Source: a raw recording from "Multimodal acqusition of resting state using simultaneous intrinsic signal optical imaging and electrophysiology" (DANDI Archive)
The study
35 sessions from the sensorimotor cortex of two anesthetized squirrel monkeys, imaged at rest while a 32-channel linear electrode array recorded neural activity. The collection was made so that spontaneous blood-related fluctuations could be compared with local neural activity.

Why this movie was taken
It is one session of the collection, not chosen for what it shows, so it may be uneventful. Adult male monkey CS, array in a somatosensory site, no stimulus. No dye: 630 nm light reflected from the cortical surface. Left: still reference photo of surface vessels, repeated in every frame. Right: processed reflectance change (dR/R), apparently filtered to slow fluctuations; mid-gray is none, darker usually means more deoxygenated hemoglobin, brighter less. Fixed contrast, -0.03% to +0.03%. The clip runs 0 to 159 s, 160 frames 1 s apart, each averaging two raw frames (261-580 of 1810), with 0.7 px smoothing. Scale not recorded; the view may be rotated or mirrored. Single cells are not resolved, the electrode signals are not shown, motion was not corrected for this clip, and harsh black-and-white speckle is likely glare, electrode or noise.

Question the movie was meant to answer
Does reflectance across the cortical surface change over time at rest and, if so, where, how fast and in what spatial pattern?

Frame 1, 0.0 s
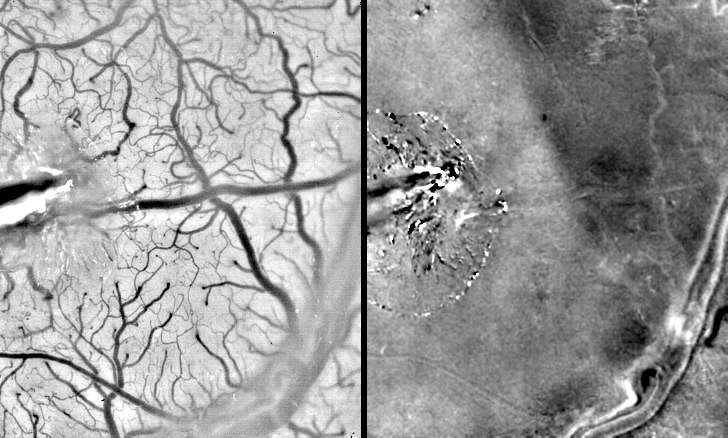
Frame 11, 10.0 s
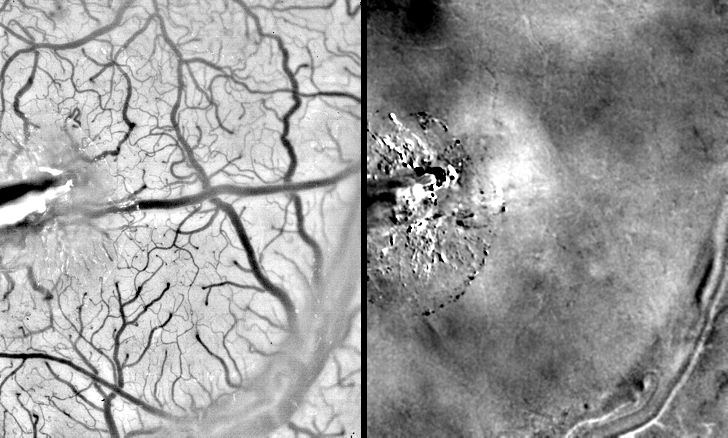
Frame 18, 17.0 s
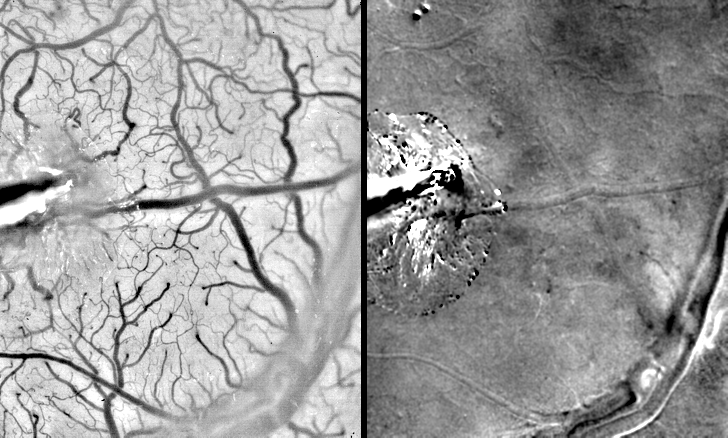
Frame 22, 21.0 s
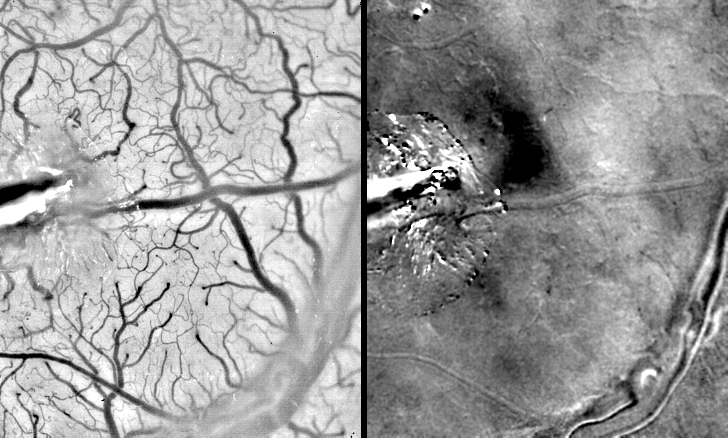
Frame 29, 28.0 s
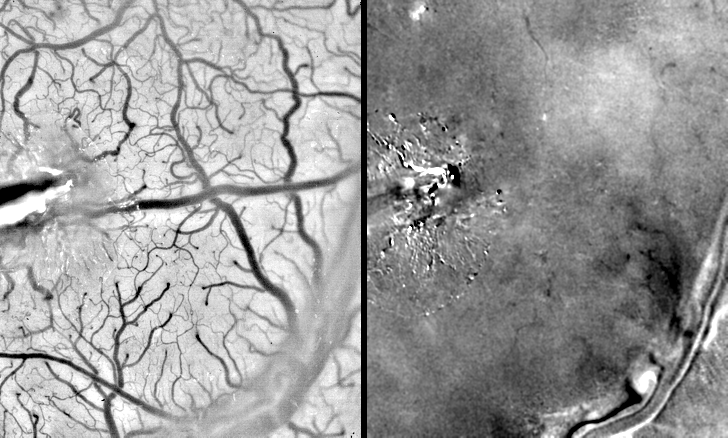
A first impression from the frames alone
The same oblique line bounds or carries several different oxygenation states, which suggests a hidden territorial edge. Seen: at 0-4 s the line separates bright array-side tissue from dark far tissue. At 9-10 s it is the outer edge of the bright array zone. At 21-22 s it is the straight outer edge of a saturated dark patch with bright tissue beyond, so the polarity is reversed. At 86-95 s a narrow dark band runs along nearly the same course, and sharp wedge-shaped borders meet it near the transverse vein at 4 s and 84-86 s. Known: arterial territories and borders between functional areas can both shape hemodynamic maps. Inference: an edge that survives sign reversal is unlikely to be an accident of one episode. It could be a boundary between arteriolar domains or between cortical areas. The foci at 31-36 s and 116-118 s that ignore it argue against a strict barrier. The notes weaken the boundary idea and do not collect these returns at one location.

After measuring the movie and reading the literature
A recurring seam divides resting cortex blood signals
In one resting, anesthetized monkey, slow blood-related brightness changes on the cortical surface often stop at the same oblique seam whichever side is brighter, and a second recording of the same cortex shows the seam too, though whether it follows brain areas or blood vessels is unknown.

What sort of boundary this is cannot be settled here: there is no receptive-field map, histology, electrode signal or unprocessed recording. What is shown is that the boundary exists in one squirrel monkey, in two overlapping recordings.

Tissue on the two sides of an oblique seam gains and loses brightness largely independently. At 0-4 s the array side is bright; at 21-24 s it is dark; the edges of these opposite episodes coincide within about 2 px. Using the seam drawn from the other movie, 6 of 9 large events in this movie have their steepest edge within 5 px of it, where about 1.2 would be expected; in the second movie it is 4 of 8. Events right at the limit make the count soft by one or two. The seam is thus preferred, not a wall: 80 s and 123 s ignore it, the 13 s edge is 17-20 px off, and the 86-95 s dark band is centred on it but has its strongest edge about 20 px away.

The reader's proposed test was whether local correlation changes abruptly. It does: strips either side correlate at -0.22, against 0.66-0.72 beside it. Drawn from the second movie and applied to this one, the seam beats random placements (p=0.003), and still does without the first 28 s (p=0.010); in frames 97-160 alone correlation is borderline (p=0.05) and step passes (p=0.010-0.017).

The decisive control is the camera shift between movies, about 51 and 210 px. Carried with the tissue, this movie's seam divides the second movie (r=-0.56, p=0.003); left at the same camera pixels it does not (p=0.37 or more). Averaging, smoothing or optics could not do that. Field-wide signal removal could deepen the anticorrelation, which is untested.

Cause is evenly balanced. The lower half lies on the oblique surface vessel. In this movie the upper half runs 18 px away, and there the seam but not the vessel divides the signal (r=0.10 against 0.61), and another thick vessel divides nothing. But the upper-half step is not significant in either movie, and in the second movie the vessel does about as well as the seam. I put a border between cortical representations at about 45% and a vascular territory at about 42%.

The record does not mention it. The nearest paper opened, PMC5167001, treats hand and face cortex in this species as separate at rest using fMRI and electrophysiology. Mapping borders by abrupt resting-correlation change is established in humans (abstracts). This is a new case of a known kind; receptive-field mapping and artery/vein identification would settle the cause.

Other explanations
1) Vascular territory (arteriolar or venous domains), about 42%. For: lower half on the oblique vessel (median -0.2 px); 847 does not separate seam from vessel in the upper half; the 21-22 s patch also stops at the transverse vessel. Against: main-movie upper half leaves the vessel; a similarly thick vertical vessel divides nothing in main (r=0.89 and 0.78, p=0.85) or in 847 at +-15 px (r=0.65, p=0.50; the +-25 px value ran out of frame). Lack of effect at one vessel does not rule out a watershed, which need not follow a large vessel.
2) Chance return of a few large events, about 7%. For: the first 28 s contribute much; late correlation is borderline. Against: cross-movie tests.
3) Vessel pigment or vessel movement, about 4%. Against: sides differ 15-40 px away.
4) Camera, lighting, averaging or filter artefact, about 2%. Two-frame averaging and 0.7 px smoothing cannot place a line in tissue, and the sensor-fixed control is null. Field-wide signal removal or band-pass filtering in the authors' processing could deepen the anticorrelation; that needs the raw data and is untested. The 160 s excerpt limits how permanent the seam can be said to be.
A fixed-delay travelling wave is not supported: anticorrelation is deepest at 8 s lag in main but 0-2 s in 847.

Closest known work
Nearest opened: PMC5167001 (passages), squirrel monkey S1 resting fMRI under isoflurane, with digit seeds in areas 3a/3b/1 and a 3b face control treated as functionally unrelated; Figure 4 caption marks an estimated hand-face border. Same: species, anesthetized rest, separable territories. Different: fMRI voxels; the face region was located by somatotopic mapping and electrophysiology. Left as new: a sharp line in unstimulated optical frames, holding with both polarities and in a second recording.
PMC9042927 (opened, passages): marmoset intrinsic imaging parcellates modalities with stimuli; amber/red light gave vessel-like stripes, a caution in favour of the vascular rival.
Not opened, abstracts only: PMC3344875, local resting signals map human areal borders; PMC6215466, abrupt resting-correlation changes define human areas; PMC6478906, macaque intrinsic imaging driven by optogenetics.

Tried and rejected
Strict barrier: rejected, 3 of 9 main events and 4 of 8 in 847 end elsewhere. Sensor-fixed artefact: rejected. Generic effect of any thick vessel: not seen at the one other vessel tested. Fixed-delay wave: not supported. Off-vessel upper half as proof against a vascular cause: tested and inconclusive, since 847 does not separate them. Vessel-traced curve in frames 97-160: step p=0.023/0.037 (+-15 px class: 12 and 20 px gave 0.023 and 0.037), local correlation p=0.12/0.20, not significant. Registration of 849 and 856 failed. A first mask covering the seam made a check fail; fixed in a check. The full 1810 frames before signal removal were not available.

